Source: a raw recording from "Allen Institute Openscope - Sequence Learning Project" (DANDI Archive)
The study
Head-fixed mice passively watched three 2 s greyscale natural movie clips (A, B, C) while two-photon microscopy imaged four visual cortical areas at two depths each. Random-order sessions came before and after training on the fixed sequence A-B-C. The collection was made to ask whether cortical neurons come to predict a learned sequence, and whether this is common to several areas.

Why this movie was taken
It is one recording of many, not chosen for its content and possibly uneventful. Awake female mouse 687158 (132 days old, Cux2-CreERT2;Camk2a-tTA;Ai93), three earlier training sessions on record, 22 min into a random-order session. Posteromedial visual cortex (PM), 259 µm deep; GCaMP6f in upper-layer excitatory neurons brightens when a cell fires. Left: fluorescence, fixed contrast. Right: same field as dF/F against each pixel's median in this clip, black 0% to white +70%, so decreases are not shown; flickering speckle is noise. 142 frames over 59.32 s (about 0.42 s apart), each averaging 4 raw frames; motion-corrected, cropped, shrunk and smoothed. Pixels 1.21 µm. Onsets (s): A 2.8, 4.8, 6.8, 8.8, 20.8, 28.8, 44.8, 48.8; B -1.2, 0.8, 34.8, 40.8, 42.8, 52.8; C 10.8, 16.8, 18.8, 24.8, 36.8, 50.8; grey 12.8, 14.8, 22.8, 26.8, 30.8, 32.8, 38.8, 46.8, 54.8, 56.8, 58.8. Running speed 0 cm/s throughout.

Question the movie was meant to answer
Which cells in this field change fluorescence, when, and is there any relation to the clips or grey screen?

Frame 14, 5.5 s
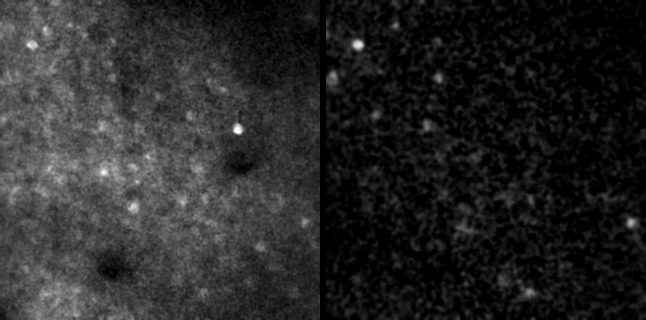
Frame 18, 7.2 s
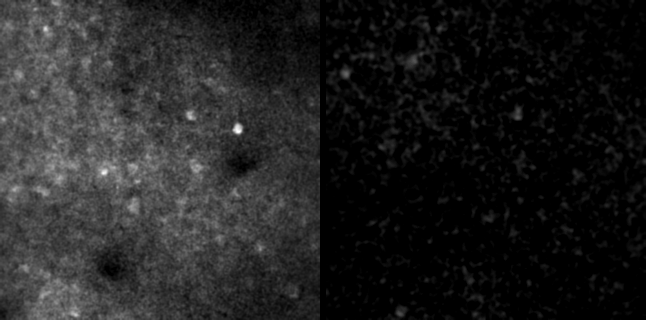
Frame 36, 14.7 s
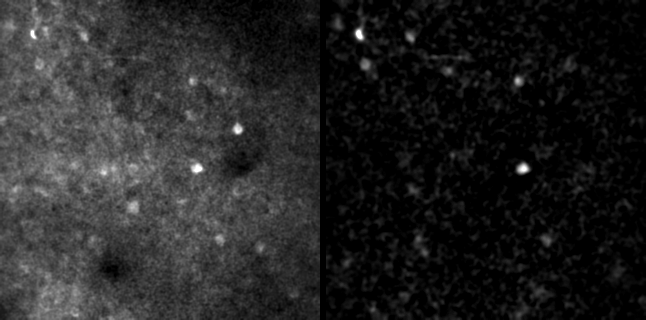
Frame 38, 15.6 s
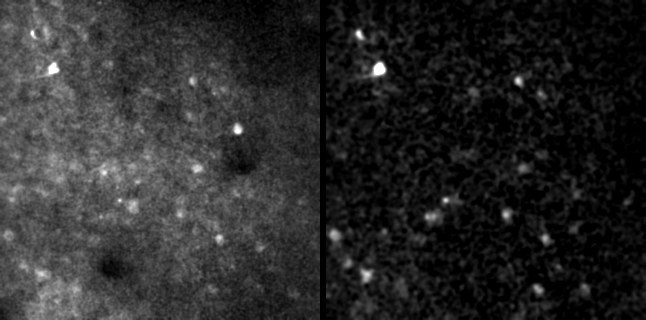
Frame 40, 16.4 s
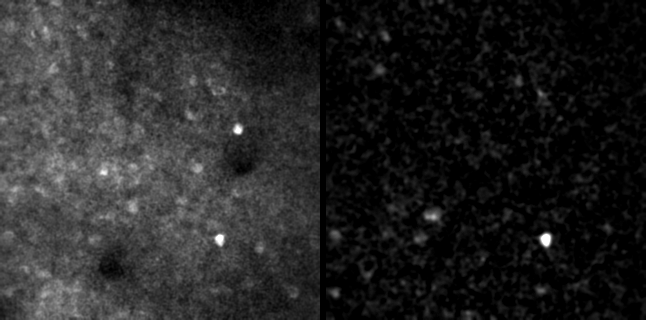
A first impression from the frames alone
One sparse neuron fires late in all five complete B clips. Seen: it is raised 1.3 to 1.8 s into B at 2.1-2.5, 36.2, 42.5-42.9, 44.2-44.6 and 54.3 s, with no comparable separate burst in A, C or grey. Two oddities remain. It was not clearly raised by 1.6 s into the B already running at the start. It is also still strong at 3.4 s, 0.6 s into A, whereas it was near baseline about 1.2 s after its 54.3 s peak, so in the first case it may have kept spiking past the clip's end. Inference: tuning to a late B scene, with variable duration.

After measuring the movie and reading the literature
One neuron fires late in one film clip
One mouse visual-cortex neuron fired late in the same two-second film clip in 9 of 17 showings over eight days, at nearly the same moment each time, but it often failed and sometimes fired elsewhere.

Tests that could not be run come first. The clip images, the cell's receptive field and the mouse's eye position are not available, so the cause is untested, and one-minute excerpts give only 4 to 7 B clips per movie.

What is seen is clear. A compact soma in posteromedial visual cortex brightened late in clip B in 5 of 5 complete showings, by 38-85%, peaking 1.4-1.8 s in. It missed the B already running at the start, so the fair count is 5 of 6. Of six transients above 15% in that minute, five began late in B and one, weak, in grey. Footprint, motion and neuropil checks show a real cell. It remains significant after correcting for the choice among 154 spots, three clips and four phases (p=0.0003).

Two other movies of this mouse show the same field, and the same soma could be found. Six days earlier, before training, it fired in 1 of 4 B clips, at 1.6 s. One day later it fired in 3 of 7. Over all three movies that is 9 of 17. The two held-out movies together support late-B tuning (p=0.006 and 0.008), but each alone is weak (p=0.07, 0.03), and other spots score as well there: this cell ranks 4th of 154.

Several measurements count against a neat story. Eight of 17 B clips failed. Five of 14 transients were off target, including a long one from A into grey on the same soma. One more, at the C-to-B border, is mixed with a spot below. So "sparse and B-only" holds for the main movie but not across days. The first burst did outlast B; its slow fall from 65% to 57% suggests about 0.5 s of firing into A, which is inferred.

The best account is that something late in B drives this cell with unstable gain, about 80% likely. An eye movement triggered by the same scene is not excluded. Learned anticipation is unlikely as the origin, though only one pre-training event says so. The changes in reliability between sessions are not significant (p=0.19-0.29), and running did not explain the misses. Averaging of four raw frames blurs timing to 0.42 s but cannot place bursts late in B.

No paper on this dataset was found. The nearest opened result, PMC8397750, reports the same pattern in V1: short movie episodes fixed in time, unstable in gain over weeks. AM-PM movie tuning is also known (PMC10619982). What is left is one PM example, with no claim about PM cells in general.

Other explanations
1. Chance, picking one of many cells. Against: selection-corrected p=0.0003 and held-out p=0.006-0.008. For: held-out rank is only 4th of 154, and each held-out movie is weak alone. About 3%.

2. Motion, focus, neuropil or neighbour bleed. Against: shift at most 0.2 px; soma-shaped fixed footprint. For: one off-target event (8.8 s, rec_16015280) is shared with a spot just below the soma (45% there, 49% on the soma), so bleed occurs, but not at late-B hits checked (1-7% there, frames 130 and 140). About 2%.

3. Learned anticipation of C or of the clip's end. Against: one identical late-B event before training, and onset precedes clip end by about 0.4-0.6 s. For: reliability was lowest before training, but 5/6 against 1/4 gives p=0.19 and 1/4 against 8/13 gives p=0.29. About 6%.

4. Eye movement, blink or arousal locked to that scene. Not testable here: no pupil or eye data. Running was 0 throughout the main movie; elsewhere hits (15-59 cm/s) and misses (4-37 cm/s) overlap. About 9%.

5. Population state deciding hits. Population event rates do not consistently separate hits from misses; a weak test.

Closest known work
Nearest: PMC8397750 (Xia 2021, opened at selected passages). Same: single excitatory cells, two-photon, repeated natural movie; short episodes (median 0.66 s) stable in time over weeks, unstable in rate. Differs: V1, GCaMP6s, one 30 s movie, no sequence training. Left as new: one example in PM with a 2 s clip in random order.

PMC8397766 (Marks and Goard 2021, opened at selected passages). Same: movie response events that appear, fade and change size across sessions. Differs: V1; it leaves higher visual areas as a future question.

PMC10619982 (Purandare and Mehta 2023, opened at selected passages). Same: 97% of AM-PM units tuned to movie segments, also in immobile mice. Differs: electrode spikes, a different movie; no tracking over days in the passages read.

PMC9481246 (abstract only, not opened): behavioural variability can contribute to drift.

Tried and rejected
- Motion, neuropil and duplicate frames: measured, not the cause.
- First timing used a 59.32/142 s step, slightly wrong; redone with 59.32/141.
- B-to-A transition for the long burst: not seen at B 42.8 then A.
- Running or population failure as cause of misses: no clear split, weak tests.
- Training effect on reliability: not significant.
- The pooled Fisher value in a check included the discovery movie and rounded counts; not used.
- The C-to-B border event (8.8 s, rec_16015280): shared with a spot below the soma, so not counted as clear firing of this cell.
- Could the processing make it? Four-frame averaging blurs time to 0.42 s and could hide single spikes, smoothing could mix close neighbours, and clipping cuts the two tallest peaks; none can place bursts late in B. The one-minute excerpts do limit the counts to 4-7 B clips each, and reliability cannot be judged beyond that. Background removal from each clip's median cannot create timing.

